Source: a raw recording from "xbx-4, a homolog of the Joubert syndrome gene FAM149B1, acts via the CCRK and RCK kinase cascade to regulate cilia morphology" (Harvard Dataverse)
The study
The authors examine XBX-4, the worm homolog of the Joubert syndrome protein FAM149B1, in sensory cilia of wild-type worms and dyf-18 mutants (DYF-18 is the CCRK kinase). GFP-tagged XBX-4 was filmed in AWA, amphid and phasmid cilia so that kymographs could be made and any particle velocities measured.

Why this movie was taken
It is one of several wild-type AWA recordings. All deposited recordings are included, both those used for kymographs and those filed as not moving or discarded, so movement should not be assumed. It shows a live worm head at the cilia of the AWA olfactory neuron. Grey is XBX-4::GFP, from a gpa-4-derived promoter (inferred from the file name); dendrites and tissue autofluorescence may also appear. Single plane, one channel (488 nm), 226 frames 0.301 s apart, 0 to 67.7 s; 0.133 µm per pixel, field about 68 µm wide. No stimulus is recorded; age, immobilisation and orientation are unknown. Frames are lightly smoothed at one fixed contrast (gamma 0.62), without bleach correction; bright spots may clip. The stack was probably motion-aligned, so shifting black edges and whole-image jumps or rotations may be artefacts. No labels identify structures.

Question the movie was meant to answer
Where is XBX-4::GFP in wild-type AWA cilia, and does any of the signal move along them, in which direction and how fast?

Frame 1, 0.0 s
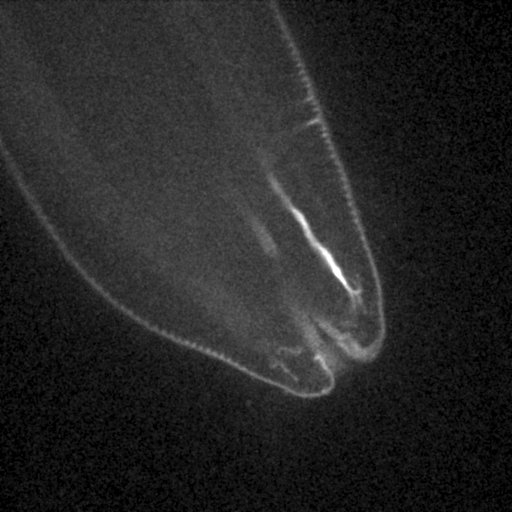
AWA is an olfactory neuron whose dendrite runs to the nose and ends in a cilium that detects odours such as diacetyl, using receptors including ODR-10. In other work, the AWA cilium is a short stalk, about 2.5 µm long (PMC11593760), that breaks into as many as 80 fine branches spreading into the dorsal and ventral lips inside the amphid sheath (PMC3965213). Cilia largely import their proteins, with intraflagellar transport (IFT) supplying them: kinesin-2 motors carry trains tipward and dynein-2 brings them back, at about 0.5 to 1.5 µm/s in worm cilia. XBX-4 regulates the kinase DYF-18 (PMC9391949), part of a pathway that shapes cilia. The movie asks whether XBX-4 travels with such trains or stays in place.

At the start, XBX-4::GFP is concentrated in one process running toward the lips, brightest over the last 13 to 14 µm before it forks. That is too long to be all stalk. Most of it is about 0.8 µm wide and is probably the dendrite ending; after a small swelling about 3.5 µm behind the fork it narrows to about 0.5 µm. The swelling is probably near the ciliary base and the narrow last 3 µm the stalk, though no base marker confirms this. The branches beyond the fork are faint. Thin, wavy strands in the opposite lip may be branches of the other AWA cilium. The ridged body outline and mouth lining are probably autofluorescence.

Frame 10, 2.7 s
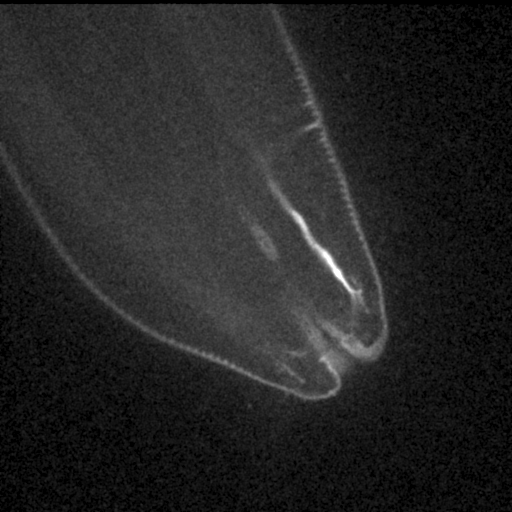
The AWA ending keeps its XBX-4::GFP in nearly the same arrangement over these 2.7 s, from the thick, probably dendritic stretch to the narrow stalk. The denser stretches stay beside the same bends, and no separate packet can be followed toward the tip or back. At typical worm IFT speeds a train would cover about 1.4 to 4 µm in this time, about half to all of the narrow stalk, so a bright one should have been caught in passage. XBX-4 may therefore be mostly held in place, or trains carrying only a few copies may be hidden in the strong background; these frames cannot separate the two.

The live head shifts slightly: the opposite lip swings by roughly 0.6 µm relative to the AWA process and settles by the end. Meanwhile the fine branches beyond the fork become somewhat clearer, the dim posterior dendrite fades a little, the strands in the opposite lip change outline, and an oval structure near the midline, possibly pharyngeal lining, sharpens. Because these changes occur together across tissues, they probably reflect tilt or small muscle movements, and do not show XBX-4 entering the branches or the branches growing.

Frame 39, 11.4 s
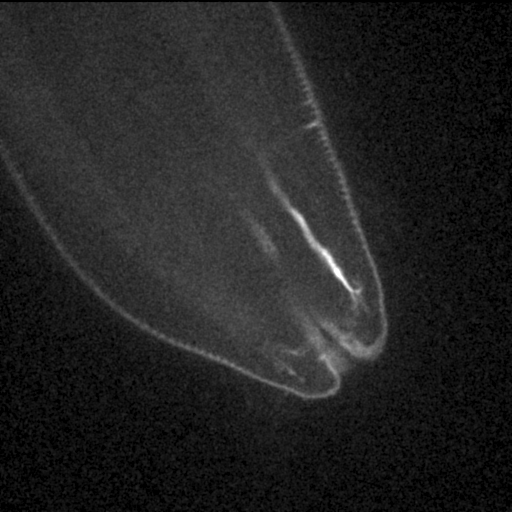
The AWA ending holds its XBX-4::GFP in a fixed pattern for another 8.7 s. The dense stretches stay beside the same bends, with the strongest signal in the few micrometres around and behind the swelling, at the probable ciliary base. At typical worm IFT speeds, a train could run the 3 µm stalk from end to end once to four times in this time, so these stretches are not packets travelling at that speed. Most of them lie behind the stalk, where IFT trains are not expected and where the process may simply be thicker or better focused. A steady profile can still hide exchange: molecules could come and go, or few-copy trains could cross the bright pool.

The thick process, midline structure, cuticle and background tissue all dim by roughly a tenth, which fits bleaching or focus drift better than XBX-4 leaving the neuron. The swelling and stalk appear to dim less, although the brightest part of the process clips, hiding some of any loss there. At the fork, one short hooked branch stays distinct while its neighbours fade, and the strands in the opposite lip change outline again. Fine branches tilting through the focal plane probably explain both; neither shows directed transport.

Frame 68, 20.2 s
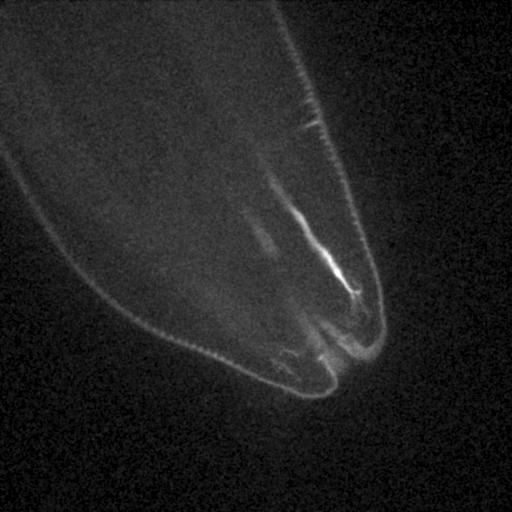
The AWA ending still keeps its XBX-4::GFP in place: the small swelling about 3.5 µm behind the fork stays within about 0.1 µm of its site through these 8.8 s, and no dense patch moves steadily toward or away from the tip. The swelling sits where the process begins to narrow, as a ciliary base would. A fixed compartment there, or simply a wider piece of the process, explains it better than a passing IFT train, though faint trains could still cross it unseen.

XBX-4 falls most steeply across this narrowing: the signal summed over the width drops by more than half between the swelling and the narrow stalk. At the fork the signal is shared out instead. Each branch looks dim, but together they carry about as much XBX-4 just at the fork as the stalk behind it, and about half as much a micrometre further on, where some branches have left the focal plane. The fork is therefore not an obvious barrier to XBX-4.

The branches in both lips fade and reappear without a consistent direction, while the hooked one remains, so slight tilting through focus is more likely than growth or delivery. The process's modest dimming probably again reflects bleaching or focus.

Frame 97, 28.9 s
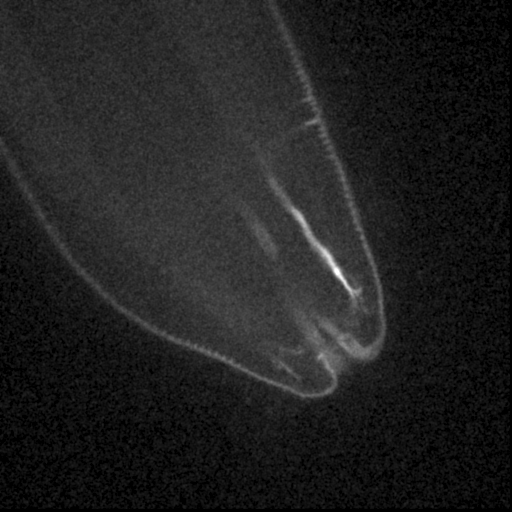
The worm moves its nose in this interval while the AWA ending shows no net redistribution of XBX-4. From about 21 to 25 s the opposite lip swings outward by roughly 1.4 µm relative to the AWA process and then mostly returns, probably through head muscle contraction. The posterior dendrite dims and recovers with it, and the stalk, hooked branch and midline structure dim too, while the thick stretch hardly changes. Such a pattern follows the tilt of the head through the focal plane and does not report XBX-4 moving.

Through this, the swelling stays at its site and no patch advances toward the tip or base. By now 29 s have passed, long enough for a train at typical worm IFT speeds to run the 3 µm stalk at least four times. Yet XBX-4 has neither piled up at the fork nor visibly drained from one end. The pool is therefore either largely retained or exchanged in balance; bleaching a short segment and watching it refill would distinguish these.

By the end the hooked branch looks like a small fork, while strands in the opposite lip again change outline. This fits thin branches tilting through focus better than remodelling. The further slow dimming of the process is probably bleaching or focus.

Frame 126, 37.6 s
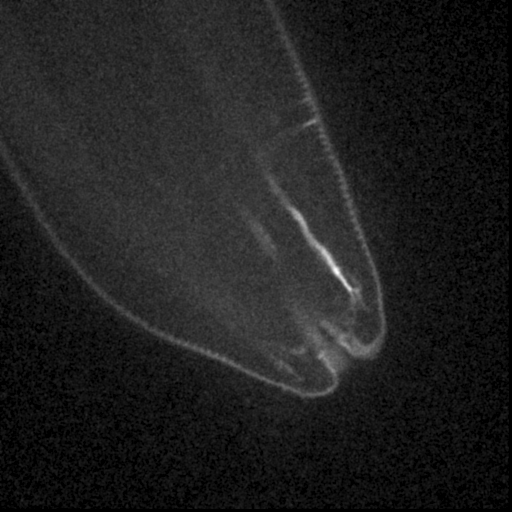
The AWA ending again holds its XBX-4 in place: over these 8.7 s the swelling about 3.5 µm behind the fork and the denser stretches keep their positions, and no patch travels toward the fork or base. A train at typical worm IFT speeds would advance about 0.15 to 0.45 µm per frame and draw a slanted line across successive frames; none appears here, although trains with few copies could still be hidden. XBX-4 need not ride trains to do its work: in other studies it regulates DYF-18 in several sensory neuron types (PMC9391949), and a resident pool near the ciliary base could, in principle, act on the kinase or on motors as they pass. That is a guess, which this movie does not test.

Beyond the fork, a thin strand toward the lip comes and goes, now faintly visible, while the fork itself stays put. This fits fine branches tilting through focus better than outgrowth or delivery. The gradual dimming continues along the whole process. The thick dendritic stretch loses about 14% and the swelling and stalk about 8 to 10%, against about 5% for tissue autofluorescence. GFP bleaching somewhat faster than the autofluorescence, with a little focus drift, remains likelier than export, but the movie cannot exclude a small loss.

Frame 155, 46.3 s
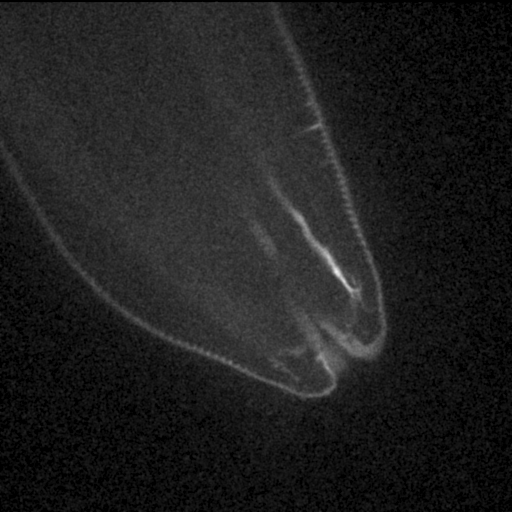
The AWA ending keeps its XBX-4 pattern, but from about 43.5 s the posterior dendrite, thick stretch and swelling all dim, while the stalk and the branches at the fork barely change. By about 45 s the posterior dendrite and thick stretch are a fifth or more dimmer than at 37.6 s, and they have recovered little by 46.3 s. The opposite lip shifts about 0.45 µm one way and then back past its starting position over the same seconds, and the midline structure is displaced. The head has therefore probably tilted, lifting the back of the process out of focus; XBX-4 draining from the dendrite would not be expected to track the lip's movement.

The swelling stays at its site, and no patch moves steadily toward the tip or base when every frame is followed, which again favours a retained or evenly exchanged pool over a conspicuous moving one. Closely spaced or faint trains could still replace one another unnoticed.

The hooked branch at the fork is distinct again after its earlier blurring, supporting tilt through focus over remodelling. A thin strand running inward from the body wall also fades while the opposite lip's strands change shape, as the same tilt would produce, without XBX-4 being delivered to the branches.

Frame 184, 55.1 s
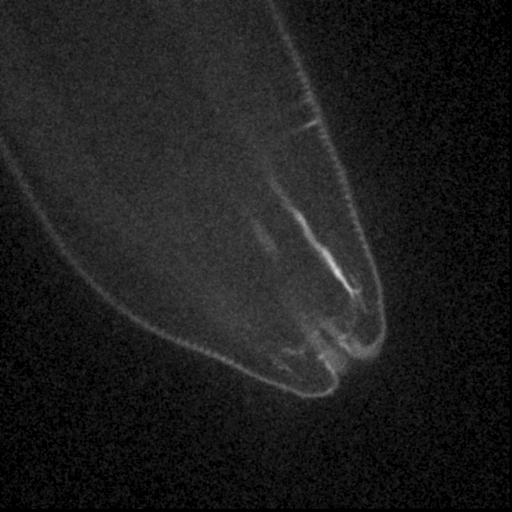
The AWA ending keeps its XBX-4 in the same place for another 8.8 s, without net movement toward the tip or base. The thick stretch and swelling partly recover by about 50 s as the lips settle, then dim again together. By 55.1 s the swelling stands out a little less, but it brightens and fades in place along the way, in step with the thick process behind it, and no matching patch travels away from it. A departing train is therefore not the simplest reading; slight focus changes could do this, although local exchange of XBX-4 or a faint train leaving the site cannot be excluded.

The opposite lip swings about 0.8 µm around 48 s and largely returns by about 51 s, and the mouth edges between the lips blur and change outline while the body wall beside the process stays nearly aligned. The lips have probably tilted or moved slightly relative to the focal plane. Beyond the fork, fine strands remain faint and come and go without lengthening steadily, so this interval again gives no evidence that XBX-4 is accumulating in the AWA branches.

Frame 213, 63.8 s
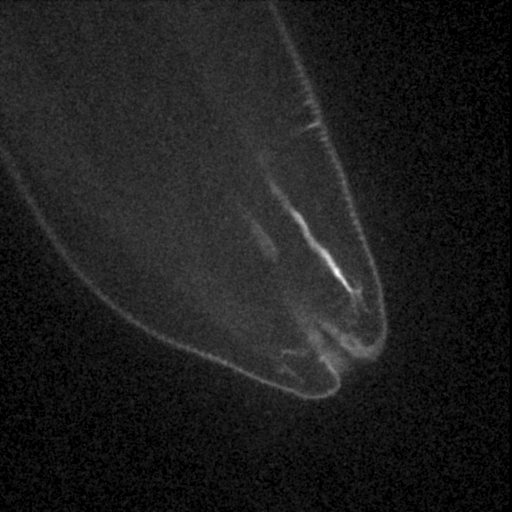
The AWA process brightens abruptly between two frames, near 58.5 s: the dendrite, thick stretch and swelling all gain about 30 to 50% within 0.3 s, and most of the gain persists to 63.8 s. Even the fastest typical IFT train would move less than half a micrometre in that time, so XBX-4 cannot have been carried along more than 10 µm of process. The midline structure, probably pharyngeal lining, brightens too, while the narrow stalk tip gains little and the cuticle and general tissue almost nothing. The head has probably slipped back into focus along the back of the process, reversing the earlier dimming.

The pattern itself does not shift: the bends, denser stretches and swelling stay in register, and no patch moves toward the tip or base. That fits XBX-4 being mostly retained, or exchanging in balance. It does not show that XBX-4 never rides IFT trains, since few-copy trains could be hidden in this pool.

The faint dendrite behind the bright stretch is clearer after the step, which alone might suggest XBX-4 arriving from the cell body, but it brightens in the same instant as everything else in that plane. The opposite lip's strands change outline again, the fork stays in place, and its fine branches show no steady gain of XBX-4.

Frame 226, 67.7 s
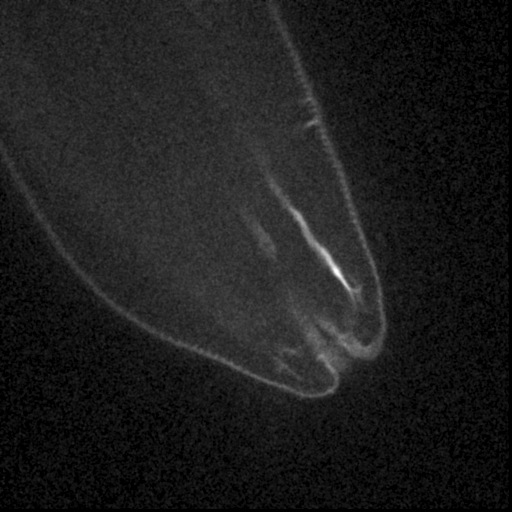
The AWA ending finishes the recording with its XBX-4 still in place. The swelling about 3.5 µm behind the fork is distinct at the site it has held throughout, within about 0.1 µm, and its brightness hardly changes over these last 4 s. Its recovery from the dimming around 55 s came at once with the rest of the process, so it argues for a change of focus and says little about what holds XBX-4 there. The fixed position does suggest a lasting structure, probably the ciliary base or a wider piece of the process. With every frame followed, no patch runs toward tip or base.

The fine branches beyond the fork and the opposite lip's strands again change from moment to moment without steady gain, as tilting through focus would produce.

Over 68 s, XBX-4 is therefore concentrated in the probable dendrite ending and ciliary base, continues at a lower level through the narrow stalk, and spreads thinly into the branches, with no visible directed movement and so no velocity to report. Retention and balanced exchange would both look like this, and few-copy trains remain possible. Photobleaching the base or stalk would be the best test.

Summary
The AWA olfactory neuron senses odours through a cilium at the nose. In other work, kinesin-2 and dynein-2 carry IFT trains along such cilia, and XBX-4 regulates DYF-18, a kinase in a pathway that shapes them (PMC9391949). Here, XBX-4::GFP is concentrated along the last 13 to 14 µm of the AWA process before it forks (0 s). Reported AWA stalks are only about 2.5 µm long (PMC11593760), so most of this is probably dendrite ending. A swelling about 3.5 µm behind the fork is probably near the ciliary base; ahead of it the process narrows from about 0.8 to 0.5 µm and its XBX-4 falls by more than half. At the fork the signal is divided among fine branches. The pattern stays fixed at 11.4, 37.6 and 67.7 s. The process dims over the minute, mostly through bleaching, and the lips swing near 21 to 25 s and 43 to 49 s, taking parts of it through focus. Near 58.5 s the back of the process brightens by about 30 to 50% within one frame, far too fast for transport.

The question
The movie answers partly. XBX-4 fills the probable dendrite ending and base, continues at a lower level through the narrow stalk, and reaches the branches, as at 0, 11.4 and 67.7 s. Without base or axoneme markers, the limits of the cilium are uncertain. As for movement, following the process through all 226 frames shows no patch running toward tip or base, so I report no direction or speed. Trains carrying about a tenth of the typical signal would probably have shown, except where the brightest stretch clips early and in the stalk, where tilt adds flicker. Fainter or closely spaced trains could still cross unseen. Fixed position does not prove retention: the receptor ODR-10 partly recovers in AWA stalks within 40 s of bleaching, and less so without IFT (PMC11593760), so a steady profile can coexist with exchange.

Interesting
1. XBX-4 falls steeply across the narrowing ahead of the swelling, and not at the fork, where the branches together carry about as much as the stalk. The fall could mark the ciliary gate, or just a thinner process. I am confident of the fall, not its cause. Co-imaging a transition-zone marker and a membrane marker, then comparing signal per membrane area, would separate these.

2. The swelling stays at one site for 68 s while dimming and brightening with the process around it. It could be the periciliary compartment, a local holding site or a wider piece of process. I am fairly sure that it stays put, but unsure what it is. Photobleaching it beside a volume marker, with z-stacks, would test exchange and thickness; an IFT marker would show whether trains assemble there.

3. A thin strand runs inward from the body wall about 33 µm behind the nose, toward the dim dendrite, and appears clearest near 37.6 s. It could be a cuticle fold or a cell process; I have low confidence in either. Non-transgenic controls and z-stacks with a membrane marker would help.

